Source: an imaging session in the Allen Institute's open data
# Visual cortex keeps reporting pictures, and their endings, as a mouse settles and its eye narrows

A mouse that had learned to earn water by spotting changes among eight photographs was shown them with nothing to earn. It ran for part of the first quarter of an hour. Then it sat down, its pupil shrank, and its eye narrowed until at times it seemed to close. This turned a routine session into a test of what visual cortex keeps when an animal winds down.

The cortex kept the identity of the picture, which could be read from its excitatory cells as well through a half-closed eye as through an open one. What changed was how much the cells fired, above all the deeper cells of two visual areas when the mouse moved. The code also had an unexpected shape: as many cells signalled that a particular picture had just vanished as signalled that it had appeared.

## The circuit and the experiment

Primary visual cortex (V1) receives signals from the eye by way of the thalamus. Its excitatory neurons excite one another, are held in check by local inhibitory cells, and project to higher areas such as the neighbouring lateromedial area (LM), which projects back. Both areas also receive inputs that track movement and arousal.

In this six-month-old male, excitatory neurons made the calcium indicator GCaMP6f, which brightens when a cell fires. Three fields, each 400 µm wide, were imaged together about 11 times a second. "Upper V1" held 294 cells at a depth of 179 µm, in layer 2/3. "Deeper V1" held 189 cells at 285 µm, and LM held 80 cells at 279 µm. The layer of the two deeper fields is uncertain, and a few of their cells may be dendrites. Below, "activity" means the summed size of calcium events, a stand-in for firing that favours bursts.

The mouse had seen the pictures in 40 earlier sessions, and this was its first session of this passive kind. For an hour, a picture flashed for 250 ms every 750 ms, with grey in between. The picture repeated until it changed, which happened 355 times, and 186 flashes were left out. Five minutes of grey screen came before and after, and a short film ended the session. All measurements below come from this one session.

## 1. The picture code survives rest and a half-closed eye

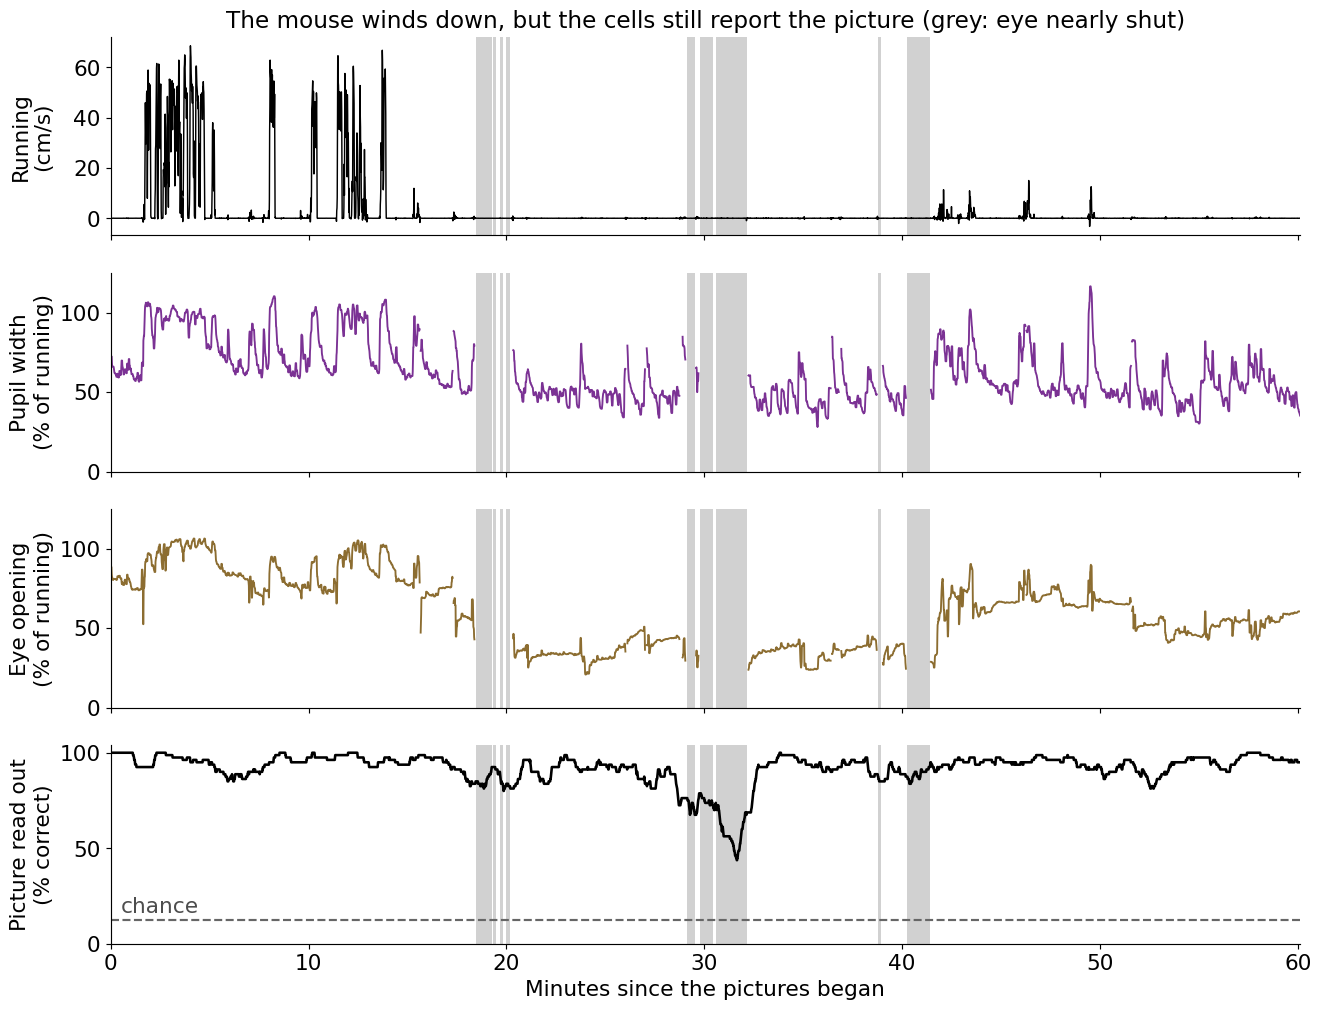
The mouse ran for 4.7 minutes of the hour, almost all within the first 14. It fidgeted for about 3 minutes and sat still with its eye open for 25. For another 20 minutes it sat with the eye narrowed, typically to 37% of its opening during running, and with the pupil at half its running width. For 5.4 minutes, mostly in three spells, the eye could no longer be tracked. The few readings from those spells show an opening of about 20%, so the eye was probably nearly shut.

The stillness and small pupil indicate low arousal, but the lids did not simply droop with it. They fell in abrupt steps, 16 of 20 times during a brief stirring, and crept open again in 20 of 24 undisturbed rests. This looks more like squinting, perhaps from an irritated eye, than like nodding off. No brain waves were recorded, so whether the mouse dozed is unknown.

The 563 cells hardly registered the narrowing. A simple classifier, tested on flashes it had not been trained on, named the picture from a single flash 97% of the time during running. It scored 95% in the still mouse with an open eye and 94% with a narrowed eye, where chance is 12.5%. Cells' responses to their best pictures kept 98% of their open-eye size.

These scores gain from signal lingering from earlier repeats, and the first flash of a new picture was named about 80% of the time. They also hide a real benefit of running. From discrete calcium events alone, the readout was 92% during running, against 74% at rest with the eye open and 73% with it narrowed.

Near-closure did real damage. Responses fell to 63% and the readout to 75%, mostly because of the middle spell; the other two still scored 80% or more. Even in the longest closure, about a minute and a half, half of the flashes were named correctly. A trace of screen light reached the microscope, but it does not explain this. Signals taken after the picture had left the screen showed the same pattern: 90% with the eye open, 90% narrowed and 65% nearly shut.

Preferences were also largely stable. Between the first and last 18 minutes, 72% of clear responses kept the same best picture. Random halves of the same periods agreed about 77% of the time, so most of the disagreement was measurement noise, with room for a little drift.

The likely reason is that a cell's preference is set by its wiring, which arousal does not rearrange. Optics probably helps too, since a small pupil can see through a narrow slit. The result does not show that the mouse perceived anything, or that pictures pass through closed lids.

## 2. Half of the responsive cells answer when the picture ends

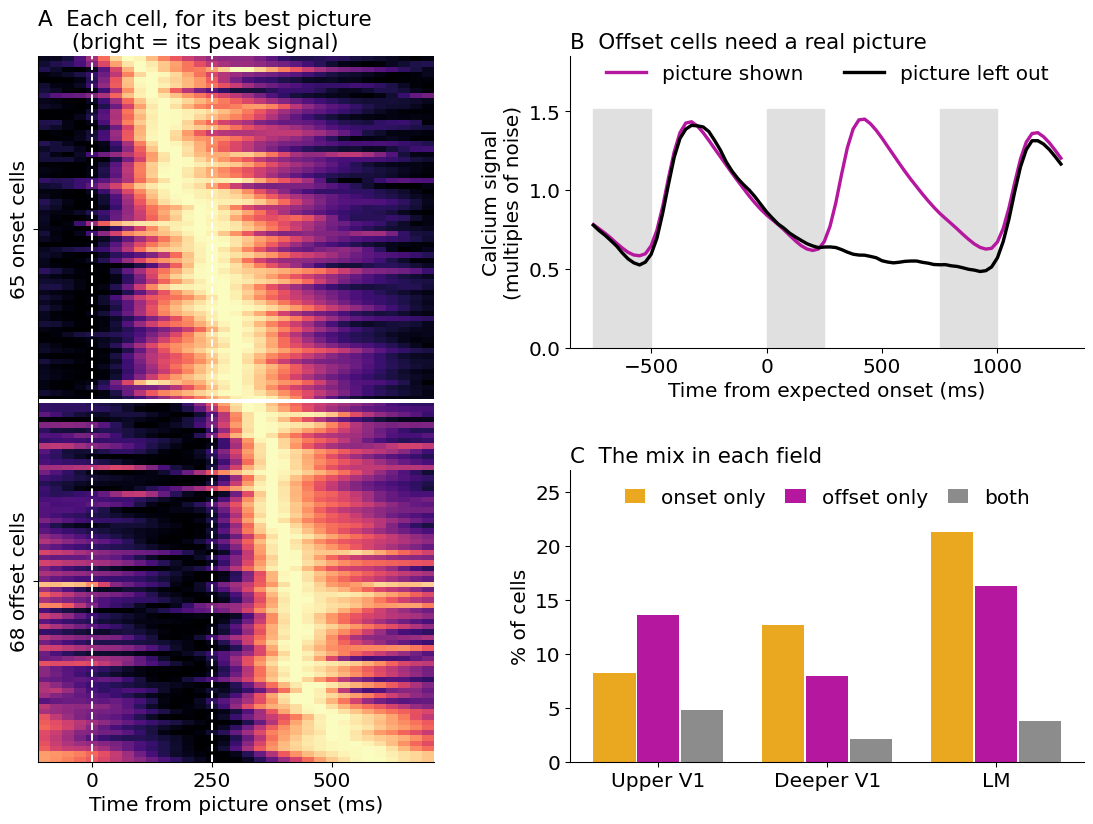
Only 154 cells, 27%, gave a clear time-locked rise to at least one picture; with flash times scrambled, at most three did. Of these, 65 rose when a picture appeared, 68 rose after it disappeared, and 21 did both. These last almost always did so for different pictures, though a second rise is hard to see on top of a first. The division was sharp. For their best picture, onset cells were four times as active during the flash as in the quarter second after it. Offset cells were nine times as active after it as during it.

The offset cells were about as selective as the onset cells. Two-thirds of the cells with an offset response (60 of 89) had it for just one picture, as did 62 of the 86 with an onset response. On separate trials, a typical cell's second-best picture drew 29% of the best offset response and 24% of the best onset response. Every one of the eight pictures had its own offset responders.

Offset signals reached half height about 70 ms after the picture ended, much as onset signals did about 90 ms after it began. They were not a timed expectation, because they vanished when the flash was left out (panel B). Nor were they simply an echo of the onset pattern. A classifier trained on events during the picture named only 23% of pictures from the events that followed it, whereas one trained on those later events named 50%.

Both kinds of cell were common in every field. In upper V1, offset cells outnumbered onset cells 40 to 24. The counts were 15 to 24 in deeper V1 and 13 to 17 in LM. This hints at a difference with depth, but its size depends on what counts as a response and it could be chance. Upper V1 reached half height about 30 ms sooner for both kinds of response, which may reflect briefer firing more than earlier input.

Earlier work with this task noted that excitatory cells sometimes respond after a picture ends (eLife 2020, PMC7043888). Here such cells made up half of the responders. Two mechanisms are plausible. When a picture gives way to grey, its dark patches brighten and its bright patches darken, so the early visual pathway receives something like a brief negative, which would suit a different set of cells. Alternatively, a cell that one picture inhibits may rebound on release. All flashes had the same length, so a response with a long fixed delay cannot be strictly excluded.

## 3. Onset and offset cells form separate, scattered groups in V1

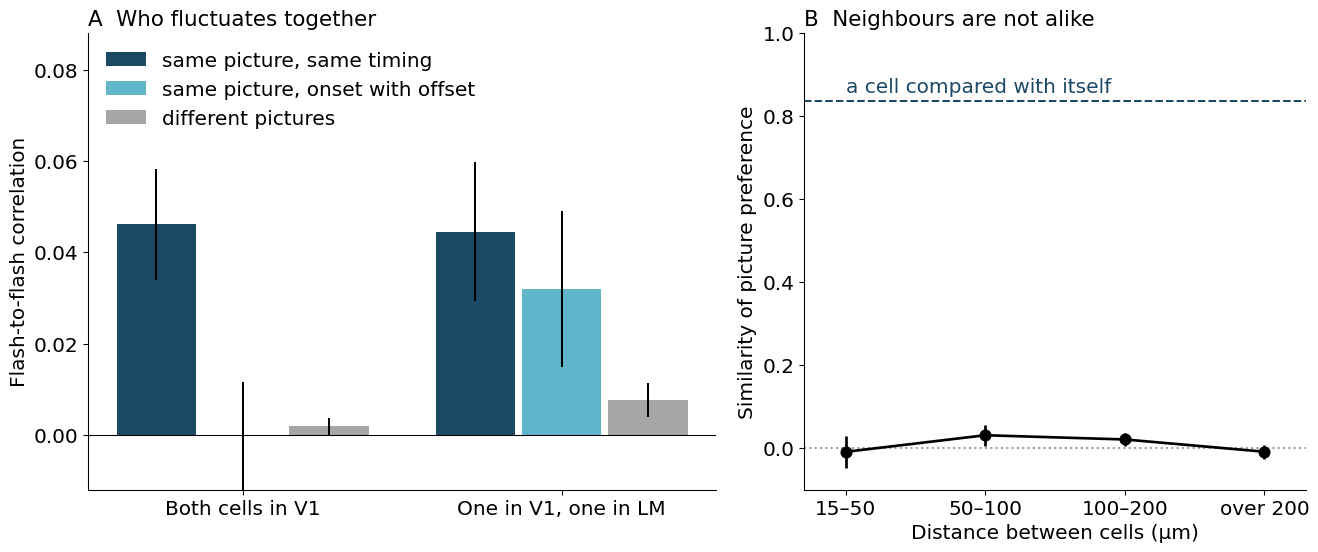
A cell's response to the same picture varies from flash to flash, and cells that share inputs tend to vary together. In the still mouse, with pupil size and eye opening accounted for, this sharing was weak but specific (panel A; error bars are standard errors).

Two V1 cells with the same best picture and the same timing had a mean correlation of 0.046 during that picture. Cells with different best pictures had 0.002. The telling case is an onset cell paired with an offset cell for the same picture. These two are driven by the same flash a quarter of a second apart, yet their correlation was zero. A flash that drove the onset group well was therefore not especially good for the offset group. Counting only discrete calcium events gave the same contrast on a higher floor, 0.047 against 0.015.

The groups were not patches of tissue. Matched cells more than 100 µm apart were just as correlated, at 0.044. Preferences showed no map either (panel B). Their similarity was −0.01 for cells 15 to 50 µm apart and −0.01 beyond 200 µm, against 0.84 for a cell compared with itself on other trials. Only touching cells were alike, and they probably share light.

The sharing reached across areas. Matched V1 and LM cells correlated at up to 0.045, depending on how responses were measured, against 0.008 for cells preferring different pictures. Here, however, timing made no reliable difference, as mixed onset and offset pairs reached 0.032.

Anatomical work shows that similarly responding neurons connect preferentially, within and between visual areas (Nature 2025, PMC11981947). Such wiring could produce these groups, with response timing as one of the features that is matched. Shared thalamic input could do so too. Measured shifts of gaze did not account for them.

## 4. Movement excites the deeper fields most, and one LM cell most of all

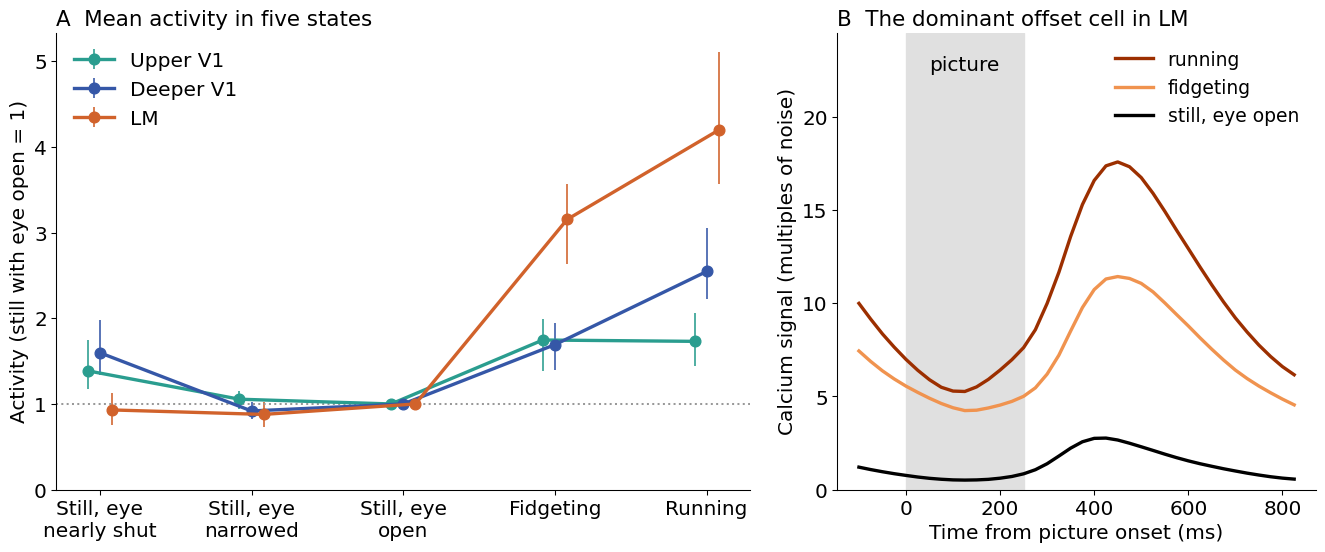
Running raised activity 1.7-fold in upper V1, about 2.5-fold in deeper V1 and 4.2-fold in LM, relative to sitting with the eye open (panel A; bars are 95% intervals). Movement reliably excited 19%, 34% and 56% of cells in the three fields, and suppressed 8%, 2% and 4%. The typical upper V1 cell was barely affected, so a minority produced the increase there. The typical cell gained 2.4-fold in deeper V1 and 2.8-fold in LM. The clearest step was thus between depths, and LM was sampled only at the greater depth.

Fast locomotion was not required. Fidgeting, with the wheel barely turning but the pupil wide, tripled LM activity. Even in the motionless mouse, LM activity roughly doubled from small pupils to the largest. Fading of the signal over the hour is not the cause, because brief stirrings after minute 40 raised LM activity fivefold over the surrounding rest. The effect also held at moments when the brain image barely moved. Nor were pictures required: running before the first grey screen raised LM activity about fourfold over rest before that screen.

LM's increase was very unevenly shared. One large neuron out of 80 supplied half of it (panel B). This cell answered the offset of most of the pictures and was nearly nine times as active when the mouse moved. Running alone roused it from near silence before a grey screen, but only to about a sixth of its activity when running and pictures came together. Without this cell, running raised LM activity 3.1-fold, not reliably more than in deeper V1.

The picture responses also argue against a simple rule that amplification grows along the visual pathway. Among established onset responders, movement enlarged the response to the best picture about 1.5-fold in both upper V1 and LM, and 1.9-fold in deeper V1. LM's excess thus lay elsewhere, partly in its offset responses, which roughly doubled.

Locomotion is known to enhance visual responses in V1, in a way that depends on visual context and is not explained by simple removal of inhibition (eLife 2016, PMC5030095). A reasonable guess is that arousal signals such as acetylcholine and noradrenaline bring cells closer to bursting. Cells poised just below that point would then gain enormously, and the indicator would exaggerate their gain.

## 5. Resting V1 grows busier when it sees less

Less vision did not mean less activity. When the eye nearly shut and picture responses weakened, overall activity rose 1.4-fold in upper V1 and 1.6-fold in deeper V1, while LM barely changed. Deeper V1 rose in all three spells, while upper V1 rose clearly in two. The rise was widespread, with about two-thirds of the cells in each V1 field more active. It did not resemble the arousal seen with movement: cells that gained with movement tended, if anything, to gain less with closure.

Other ways of removing the pictures had a similar effect. When the flashes gave way to the final grey screen, activity rose by 28% in upper V1 and 50% in deeper V1, with no rise in LM. Much of this came in the first minute, when V1 activity roughly doubled. In upper V1, the cells that gained on the grey screen tended to be those that gained with closure (rank correlation 0.33). In the still mouse, even a single missing flash left deeper V1 37% more active than during the flash before, although upper V1 did not change.

One reading is that familiar flashes excite a few V1 cells while recruiting inhibition that holds down many others, so that removing the flashes releases them. Two observations limit this reading. At the start of the session, when the mouse was more alert, grey was no better than pictures for upper V1 and somewhat worse for deeper V1. The pupil was also a little smaller during the final grey screen than just before it. A shift towards sleep-like bursting could therefore contribute, and this session cannot separate the two.

## 6. A change of picture is a modest event

In the task, a change was the cue for reward. Here it raised activity over that for well-repeated flashes by 11% in upper V1, 17% in deeper V1 and 35% in LM. The upper V1 figure was barely distinguishable from zero, and that field's clear responders answered the first flash and later ones equally (ratio 0.98). Some cells did favour changes. Those picked for responding to a change were 1.7 times as active for changes as for repeats on separate trials.

No signal of surprise is needed to explain this. Picture-specific adaptation, accumulating from one area to the next, could produce both the advantage for changes and its larger size in LM.

Missing flashes drew a clear rise from only about 1% of cells, mostly in deeper V1. Electrical recordings in this task likewise found no distinct omission response in visual cortex, only firing that ramps on through the gap (Science Advances 2025, PMC12094227). The extra activity in deeper V1 during gaps need not signal surprise either.

## 7. Many quiet cells are waiting for other stimuli

Most cells had no clear response to the eight pictures, but many of them were not blind. The film drove 52% of all cells in a pattern that repeated across showings, or 36% when only discrete events were counted. An equal amount of picture viewing revealed such a pattern in only about 16%. Of the 409 cells without a clear picture response, between a third and a half followed the film. V1 was 1.9 times as active during the film as in the last minutes of pictures, although the mouse remained still and its pupil small.

The quiet cells also carried weak picture signals. By a looser test, more than half of all cells distinguished the pictures to some degree, and the 409 together named the picture on about 60% of flashes. Yet they added little: the 154 clear responders alone scored 91%, against 92% for the whole population.

The simplest explanation is narrow tuning: eight stills rarely contain what a given cell wants, whereas a moving scene offers many chances. Long familiarity may have thinned the response further, as familiar pictures are known to recruit fewer excitatory cells than new ones (eLife 2020, PMC7043888).

## What this adds up to

In this mouse, which cells answered a picture was largely stable, while how much the circuit fired depended strongly on state. Each familiar picture called up one small, scattered group of cells on arrival and another on departure. The message was clearest during running, survived rest and a narrowed eye, and faded only partly when the eye nearly closed. Whether the differences between fields belong to layers and areas in general cannot be settled with one field of each.

